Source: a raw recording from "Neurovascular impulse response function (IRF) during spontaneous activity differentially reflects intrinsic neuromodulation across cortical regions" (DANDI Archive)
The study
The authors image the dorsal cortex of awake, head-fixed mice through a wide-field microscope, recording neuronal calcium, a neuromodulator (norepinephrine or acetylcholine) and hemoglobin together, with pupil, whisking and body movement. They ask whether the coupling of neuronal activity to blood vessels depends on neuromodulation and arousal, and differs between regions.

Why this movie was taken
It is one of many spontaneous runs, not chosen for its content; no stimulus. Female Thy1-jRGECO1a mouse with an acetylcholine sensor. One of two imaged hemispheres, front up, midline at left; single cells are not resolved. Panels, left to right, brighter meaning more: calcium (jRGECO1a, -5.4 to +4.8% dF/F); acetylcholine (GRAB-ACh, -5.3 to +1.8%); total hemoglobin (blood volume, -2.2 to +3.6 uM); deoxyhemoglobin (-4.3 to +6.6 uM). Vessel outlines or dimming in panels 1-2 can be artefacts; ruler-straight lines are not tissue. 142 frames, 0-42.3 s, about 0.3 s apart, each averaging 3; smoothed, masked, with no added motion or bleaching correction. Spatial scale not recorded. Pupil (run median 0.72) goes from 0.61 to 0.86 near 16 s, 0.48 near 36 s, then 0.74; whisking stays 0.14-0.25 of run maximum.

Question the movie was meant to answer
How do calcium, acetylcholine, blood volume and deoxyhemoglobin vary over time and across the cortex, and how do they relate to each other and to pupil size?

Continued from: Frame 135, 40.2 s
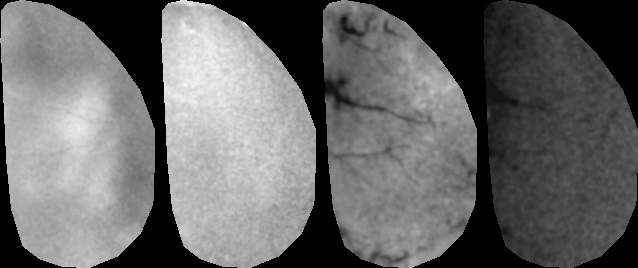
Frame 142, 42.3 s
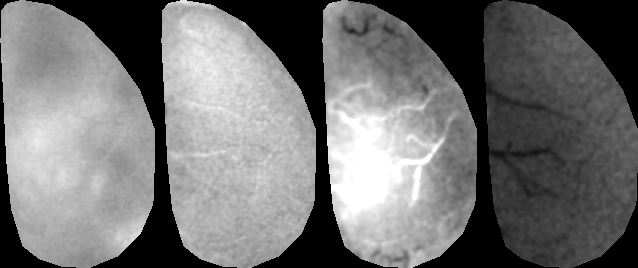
Functional hyperaemia, the local rise in blood supply that follows neuronal activity, now appears in its clearest form. Neurons in central and medial mid-posterior cortex fire together at 40.5–40.8 s; arterial branches there, an anterolateral branch and a lateral feeder begin to fill at 41.1 s and are strongly filled by 41.4 s, while the blush spreads through the medial tissue by 42.0 s. Neurons beside the feeder are also unusually active, though less than medially, so local dilation there may suffice; dilation travelling upstream along the vessel wall is possible but not shown. Deoxyhemoglobin stays low in the feeder, and the medial veins stand out most clearly as cleared at 42.0 s, as oxygenated blood passes downstream.

Acetylcholine surges at the same time, probably with arousal. After its peak GRAB-ACh stays brightest anteriorly, where calcium reaches its own maximum but remains far below the medial level, and where blood volume first falls. Firing therefore seems to set where blood goes better than acetylcholine does, though acetylcholine may strengthen the response. The midline venous loss lasts over a second and precedes the arterial filling, as expected if veins make room for it.

By 42.3 s calcium and GRAB-ACh are past their peaks but still above nearly every earlier frame, and medial blood volume stays high.

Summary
Awake cortex here combines a slow vascular rhythm, fast local neuronal bursts and broad acetylcholine fluctuations. From 0 to about 36 s lateral arterial branches empty and refill every 3–5 s, nearly stopping near 9.9 s and returning by 13.5 s. Deoxyhemoglobin lags blood volume with opposite sign by about 0.6 s, as expected when inflow slows and recovers. Territories of excitatory neurons burst and fall silent within a second, especially laterally; refilling often precedes local firing.

Acetylcholine is not quiet during the rhythm. GRAB-ACh brightens across the hemisphere with mean calcium at 2.7, 7.5 and 18.9 s and most strongly at 24.3–25.5 s. It then declines and, except at 30.9 s, stays low from about 30 s to 37.2 s, around the pupil minimum, before stepping up at 37.5, 39.3 and 40.2 s. Central and medial neurons fire together at 40.2–40.8 s, and medial mid-posterior arteries and tissue fill strongly from 41.1 s while the veins clear. At 42.3 s calcium and GRAB-ACh are past their peaks but above nearly every earlier frame.

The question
The movie answers it partly. Calcium varies locally and predicts filling weakly during the rhythm: the 29.1 s burst brings no lateral filling, though anterolateral activity at 19.5 s is followed by filling there. It predicts filling clearly at 40.5–42.3 s, after about a second and most strongly in medial mid-posterior cortex. Mean GRAB-ACh and mean calcium rise and fall together without measurable lag (correlation about 0.8 before 36 s, and little changed by allowing for hemoglobin), whereas focal bursts are only faintly copied. On a comparable microscope, calcium crosstalk into GRAB-ACh was about 3–9% and most of the correlation was attributed to physiology [PMC11177117]; the shared signal here is larger than that. The pupil relation is partial: no sustained acetylcholine rise as the pupil widened to 16 s, but both fell from about 26 to 36 s and then rose together. One strong event cannot show that acetylcholine changes coupling.

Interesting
Medial veins lose blood at 40.2 s, about a second before arteries fill. In other mice the midline draining veins do this when locomotion starts, perhaps making room for inflow [PMC11931294]. I am fairly confident of the loss but not its cause, since movement in depth is possible. Body-movement traces with two-photon vein diameters would test it. The lateral feeder fills beside neurons that are also active, so upstream dilation is not needed.

The 3–5 s rhythm may be vasomotion, although it is at or above the usual 0.05–0.25 Hz band [PMC12361817], or a breathing or blood-pressure rhythm. An oblique vessel lying over the arterial feeder gains and loses deoxyhemoglobin about 0.3 s before the medial veins, and breathing changes can alter oxygen in pial arteries [PMC6893036]; a neighbouring vein is not excluded. I am confident the rhythm recurs, but not of its source. Recording respiration, arterial pressure and calcium together, then silencing cortex locally, would separate these.

Lateral territories switch from burst to deep silence within 0.3–0.6 s, as at 16.2–16.5 s and 26.4–27.0 s, often during low flow. These may be local off-periods of quiet wakefulness. I am fairly confident of the switching but not its cause, and hemoglobin absorption may deepen the troughs. Multisite electrodes and interneuron silencing would test network inhibition.

